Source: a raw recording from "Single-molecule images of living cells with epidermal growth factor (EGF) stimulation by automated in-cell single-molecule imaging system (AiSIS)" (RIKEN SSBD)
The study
The collection holds one short movie per well from the inner 60 wells of a 96-well plate (33 available here), apparently imaged in sequence on one day. In the group's paper on this system, serum-starved CHO-K1 cells expressing human EGFR-GFP were found, focused and imaged automatically, and a robot added EGF (up to 60 nM) or mock solution.

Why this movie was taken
It is one well of that automated series, not chosen for what it shows. Grey is GFP-tagged EGF receptor in the basal membrane, seen by TIRF with 488 nm light (label and optics inferred). A spot may be one receptor, a cluster or unresolved neighbours. One field, 512 x 512 pixels, 37 µm across; 100 consecutive frames, 33 ms apart, 0 to 3.3 s. EGF dose or mock is unknown. 'AD' in the file name may mean after addition; the delay is unknown and no addition is recorded during the movie. The deposit was scaled to 8 bits, so brightness cannot be compared between movies and bright spots may be clipped. Frames were lightly smoothed, with one fixed contrast, no time binning and no bleaching correction.

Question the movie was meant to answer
How are EGFR-GFP spots distributed in the basal membrane, and how do their positions, number and brightness behave over 3.3 s?

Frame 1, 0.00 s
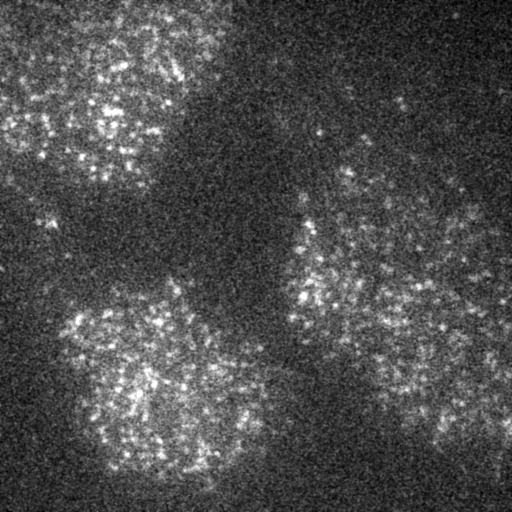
EGFR is a single-pass receptor tyrosine kinase that diffuses in the plasma membrane, alone or in preformed dimers. In other work, EGF binding favours dimerisation, the kinases phosphorylate each other's tails, adaptors such as Grb2 dock there, and receptors slow, cluster and enter clathrin-coated pits. CHO-K1 cells have little or no EGFR of their own, so the human EGFR-GFP is essentially the whole receptor pool. TIRF lights only the membrane within roughly 100–200 nm of the glass, so the movie probes how receptors move, gather and disappear there over 3.3 s.

At the start, parts of at least three cells press their basal membranes to the glass, each studded with receptor spots, while the ground between them is nearly empty. Receptors are unevenly spread: brighter spots crowd in patches and near some margins, over a haze that probably combines fast-moving or unresolved receptors with slightly deeper fluorescence. The right-hand cell carries sparser, dimmer spots, through lower expression or looser adhesion. The brightest spots could be clusters, coated pits, endosomes just beneath the membrane or simply crowded neighbours. A few isolated spots beyond the dense footprints may sit on thin, weakly attached membrane. This clustering alone cannot tell whether EGF is bound.

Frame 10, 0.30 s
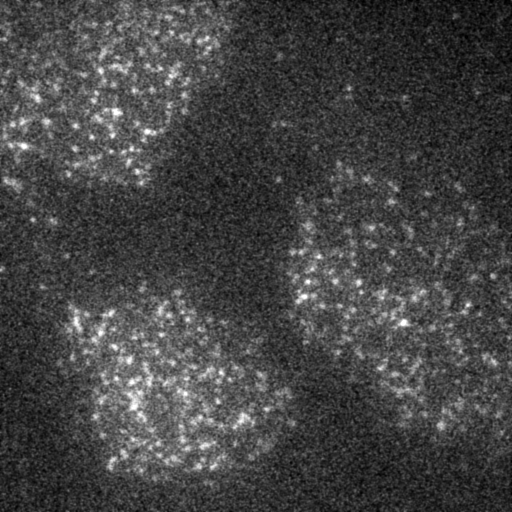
Receptors are reshuffling within stable cell footprints: most spots have changed position, merged or vanished in 0.3 s, while the cells' adherent outlines barely move. That is the pace expected of membrane diffusion. With a coefficient of about 0.1–0.3 µm²/s, typical of EGFR in other studies, a receptor wanders roughly 0.3–0.6 µm in this time, close to the spacing between neighbours here, so individual identities are quickly lost.

A minority stays put. The compact bright group near the right margin of the lower cell persists throughout, changing shape but moving little, as do a few bright spots in the upper cell and along the left edge of the right-hand one. These are probably receptors held in clusters, coated pits or cytoskeletal corrals, though chance crowding could mimic some.

The brightest patch in the upper cell and the isolated spots beside it have dimmed, probably mostly through GFP bleaching and dispersal; internalisation cannot be distinguished here. Slow and fast receptors coexist with or without EGF, so dose remains unresolved.

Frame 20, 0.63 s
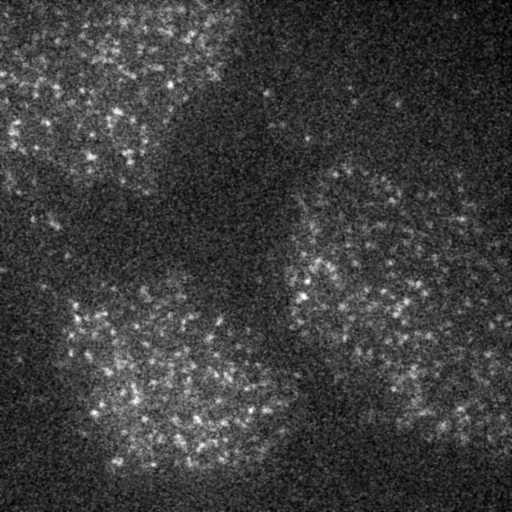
Most receptors go on diffusing and exchanging neighbours, while a few stay trapped for the whole interval. One bright spot in the left interior of the lower cell holds its place within roughly 0.2 µm, then fades at the end. The brightest spot inside the right-hand cell stays within about 0.1 µm throughout, though it dims by about a third. A pair at the left edge of that cell and several spots in the upper cell also stay. Free receptors would typically move 0.4–0.6 µm in this time, so corrals, clusters or coated pits are likely holding these.

Retention can also end. The compact group near the lower cell's right margin has broken into separate, dimmer spots, so it was a temporary gathering or chance crowding, less stable than I suggested.

The lower cell's spots and haze are dimmer overall while its footprint holds, which favours GFP bleaching over detachment. Net internalisation is unlikely to be this fast.

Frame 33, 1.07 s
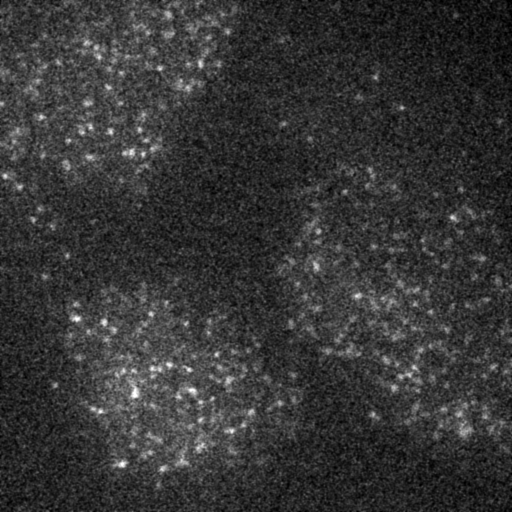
Receptor retention looks patchy and sometimes reversible, while most receptors keep mixing by diffusion. In the left interior of the lower cell, the bright site lasts the whole interval, alternating between compact and elongated over about 1–1.5 µm. It must hold several unresolved emitters, perhaps a cluster or coated pit with receptors passing alongside, or an endosome just beneath the membrane. If this is the site I described as fading, that dimming was a fluctuation, not a loss. A spot at this cell's lower-left margin also stays close to its position, at times appearing double.

The pair at the left edge of the right-hand cell weakens and is gone by the end, so that site held detectable receptors for only about a second; bleaching or escape could explain it. Several isolated spots between the upper and lower cells barely move, suggesting receptors anchored on thin membrane or material stuck to the glass.

Spots and haze are dimmer again within nearly unchanged footprints, supporting bleaching.

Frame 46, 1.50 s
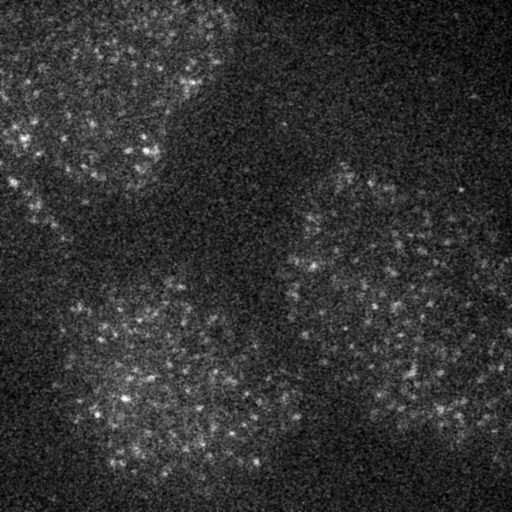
Most receptors keep diffusing, and some of the longer-lived gatherings now move or turn over. In the lower cell's left interior, the bright site dims around 1.20–1.27 s, becomes compact again by 1.37 s and ends about 0.8 µm from where it began. That fits a mobile cluster or a near-membrane endosome, or one receptor group replacing another, better than a single fixed coated pit. A bright spot nearer the cell's centre holds for about 0.2 s, then is lost through bleaching, escape or dispersal.

At the upper cell's margin facing the gap, receptor groups persist with changing shapes, and a patch farther inside has brightened since 1.20 s. Bleaching cannot brighten a site, so receptors have probably converged there, perhaps by chance, though GFPs recovering from a dark state could add to it.

Spots beneath the upper cell now form a shifting, oblique row, as expected of receptors moving in a thin membrane strip. One spot within the row and an isolated one nearer the lower cell stay within about 0.1 µm throughout. Some receptors there therefore look anchored, on the strip or on the glass, while their neighbours move.

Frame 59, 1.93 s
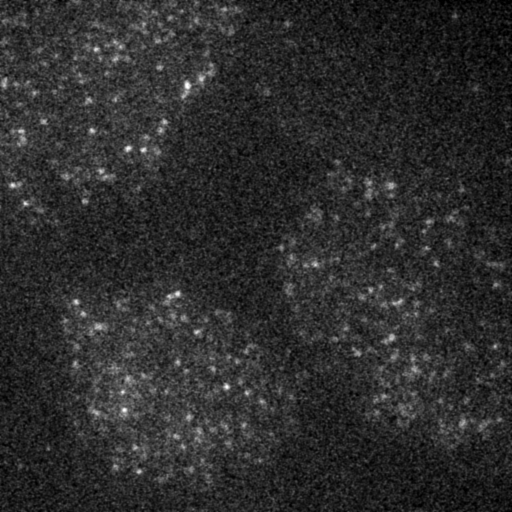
Most receptors continue to diffuse, but some membrane sites hold or repeatedly regain them. The clearest lies in the right interior of the lower cell, where a spot stays within about 0.1–0.2 µm apart from a faint moment near 1.73 s. From 1.80 s, a second spot about 1.5 µm away also holds and brightens, and a third continues the oblique row. Free receptors would typically wander 0.4–0.7 µm in 0.43 s, so these are probably confined, perhaps along cytoskeleton or in coated pits, though the alignment may be chance.

The left-interior gathering is less stable: it splits into several spots by 1.80 s, weakens, then gives way to one compact spot about 0.8 µm from the starting position. This favours receptors regrouping over one intact cluster or endosome.

Receptors remain enriched at the upper cell's gap-facing margin, forming a short line, while its inner patch disperses into a few spots. The oblique strip beneath loses the spots at its end farther from the upper cell by about 1.8 s, through bleaching, diffusion or lift-off. At its nearer end spots remain bright, and the anchored spot within the strip still returns at the same place.

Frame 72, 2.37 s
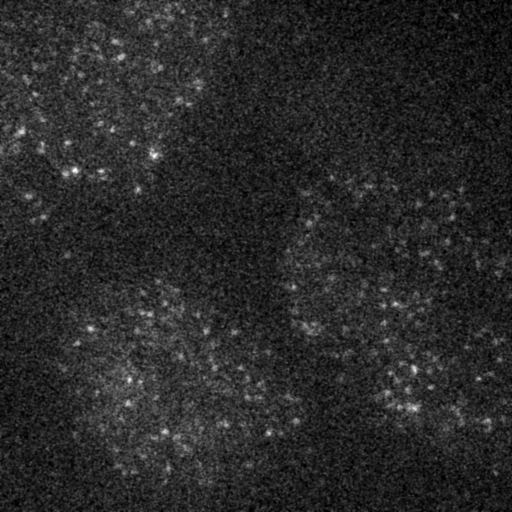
Diffusion keeps replacing the receptors at most sites, while a few places hold them for longer. Of the two held spots in the right interior of the lower cell, the second is lost by about 2.0 s, but the first stays within about 0.2 µm until 2.33 s, then weakens. Having lasted more than 0.8 s since 1.50 s, it is probably confined. In this cell's left interior, the compact spot fades after about 2.13 s as others appear roughly 2 µm away. Haze persists there, perhaps from closer adhesion or receptors in vesicles just inside the cell.

The brightest spot at the upper cell's gap-facing margin holds until about 2.20 s, then is lost as the line breaks up, so that alignment was temporary. Meanwhile, receptors in the right-hand cell's lower part form a brighter group that persists from about 2.07 s. Bleaching cannot produce this gain; receptors probably converged, or the membrane moved closer to the glass. EGF dose remains unresolved.

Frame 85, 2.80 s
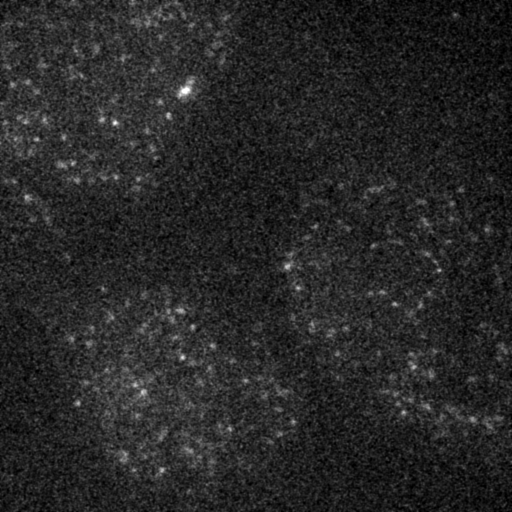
Receptor signal has gathered sharply at one site on the upper cell's gap-facing margin while most receptors elsewhere keep exchanging. A modest spot there at about 2.43–2.60 s brightens from 2.67 s into the brightest structure in the field, elongated to roughly 1 µm and drifting only a few tenths of a micrometre. Bleaching cannot cause this gain, and the size suggests several emitters. Receptors may have converged, a receptor-carrying vesicle may have neared the membrane, or a small membrane fold may have settled on the glass. No outward spread is seen, so vesicle fusion has no particular support, and EGF is not required.

In the lower cell's left interior, three spots hold from 2.60 s; one is lost by 2.73 s, but two, about 1 µm apart, stay within about 0.3 µm until 2.80 s, suggesting brief confinement in that hazy region.

The right-hand cell's lower group loosens and dims, so that enrichment was temporary, though receptors still line the adjoining margin.

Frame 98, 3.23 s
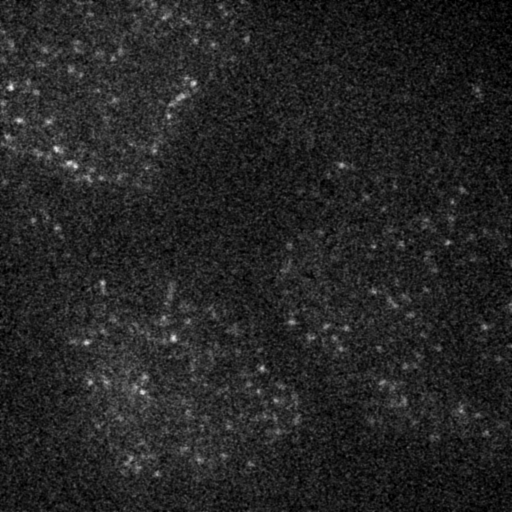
Receptor signal on the upper cell's gap-facing margin has dispersed from its sharp gathering, while the margin itself stays lined with receptors. The bright structure holds to 2.87 s, fades by 3.00 s and leaves a row of separate spots about 3 µm long. Spreading along the edge would explain the row, but one spot in it was already there, and bleaching or relaxation of a membrane fold could contribute. Such a brief existence argues against a stable coated pit, which in other cells lasts about a minute [PMC2731173]. From about 2.9 s, spots also line this cell's lower edge, peaking near 3.07 s, so receptors have probably converged there or the edge has settled closer to the glass.

In the lower cell's left interior, one spot stays within about 0.2 µm throughout, so it is probably confined. A pair seen late at the right-hand cell's left edge is lost by about 3.10 s; it lies apart from the one that faded near 1 s. At the lower cell's upper margin, a compact spot seen at 3.03–3.10 s blurs into a faint streak by 3.20 s, perhaps receptors on a thin, moving protrusion.

Over the movie, mostly mobile receptors exchange among short-lived gatherings and a few holding sites; EGF dose remains unresolved.

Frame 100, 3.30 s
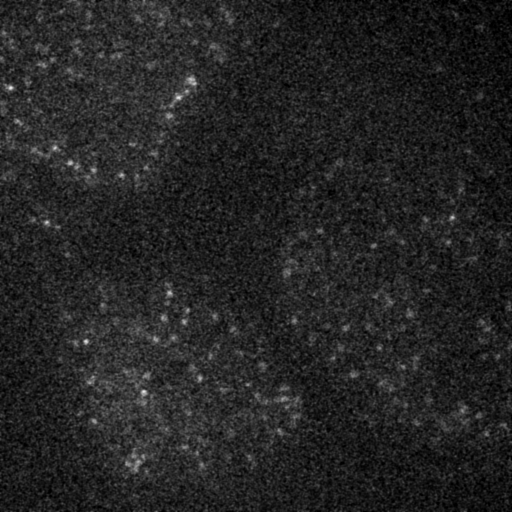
Over these last 67 ms, receptors mostly jitter and flicker within unchanged footprints, as expected when a free receptor typically moves only about 0.2–0.3 µm. Spots staying put for this long therefore say little about trapping by themselves. The lower cell's left-interior spot matters more, because it extends the hold seen earlier and still favours confinement.

The row on the upper cell's gap-facing margin persists, and its lower edge stays lined with dimmer spots, so receptors remain enriched along both edges. In the oblique strip beneath, a middle spot appears between two others and brightens, consistent with receptors still moving in a thin process.

The elongated signal at the lower cell's upper margin resolves into a compact spot with fainter neighbours. At about 1.5 µm it was too long for one diffusing receptor to trace in a single frame, so several receptors on a thin protrusion is likelier. That cell's bright upper spot dims within two frames, through bleaching, blinking or escape.

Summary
EGFR-GFP, a receptor tyrosine kinase, diffuses in the basal membrane of three adherent CHO-K1 cells, pausing in places and crowding in others. At 0.00 s receptors stud each footprint unevenly, over a haze of unresolved or deeper fluorescence. By 0.30 s most have reshuffled, as diffusion predicts. Many gatherings are brief: the group near the lower cell's right margin breaks up by 0.63 s, and an early pair at the right-hand cell's left edge lasts about a second. Roughly one spot in twenty holds its place for about a second or longer, more than free diffusion allows, so a corral, cluster or coated pit probably confines it. Receptor signal twice concentrates on one stretch of the upper cell's gap-facing margin: broadly until about 2.2 s, then sharply from 2.67 s, resolving into a row by 3.00 s. Spots and haze dim together while footprints largely hold, favouring GFP bleaching or dark states over detachment or fast internalisation. Nothing shows whether EGF is bound.

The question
The movie answers it partly. Distribution is clear: at 0.00 s receptors crowd in patches within footprints, and by 3.30 s the remaining spots are relatively enriched near cell edges. Positions change quickly: spots followed for 0.3 s typically move about 0.3 µm, consistent with 0.1–0.2 µm²/s and with 0.11 µm²/s for unstimulated EGFR-eGFP in CHO cells [PMC6650801]. Crowding still prevents following most receptors for long. About 5% of spots are found within 0.15 µm of the same place for most of the next second, against under 0.5% in simulated free diffusion at those rates. At a fixed threshold, spots in the cells' brighter parts fall from about 450 at 0.00 s to 250 at 1.93 s and 150 at 3.30 s; mean signal above background falls to about 41% in the upper cell, 36% in the lower and 27% in the right-hand one. Bleaching hides any slower biological loss. Monomers and dimers cannot be separated, and EGF dose cannot be inferred.

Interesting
1. Edges keep more of their spots than interiors. Spot density in the upper cell's outer micrometre falls by about 40%, but by about 70% more than 3 µm inside; the other cells show the same trend, with losses of about 50% at the edge and 80–90% at the centre. Unbleached receptors may enter from membrane beyond the evanescent field, since in 3 s they would travel only 1–2 µm. Uneven illumination or closer edge adhesion could also contribute. The pattern is clear, the cause a guess. Test: map spot density against edge distance at several laser powers, with a membrane dye.

2. A few sites hold receptors for two seconds or more: one in the oblique strip recurs at the same place for nearly the whole movie, and one in the upper cell lasts until about 2.8 s. In other work EGFR alternates between free, confined and immobile states and gathers in coated pits even without ligand [PMC4648588]. Spots stuck to the glass remain possible. The holding is clear, its cause unknown. Test: label clathrin and compare held fractions with and without EGF.

3. One stretch of the upper cell's margin is about twice as bright as the cell's mean from 1.5 to 2.0 s, subsides by 2.3 s, then reaches three times the mean at 2.80 s. Both the recurrence and the brief bright structure suggest a membrane fold or shifting adhesion as much as receptor convergence; a passing vesicle is also possible. Its appearance is certain, its nature unknown. Test: two-colour imaging with a membrane dye and clathrin.

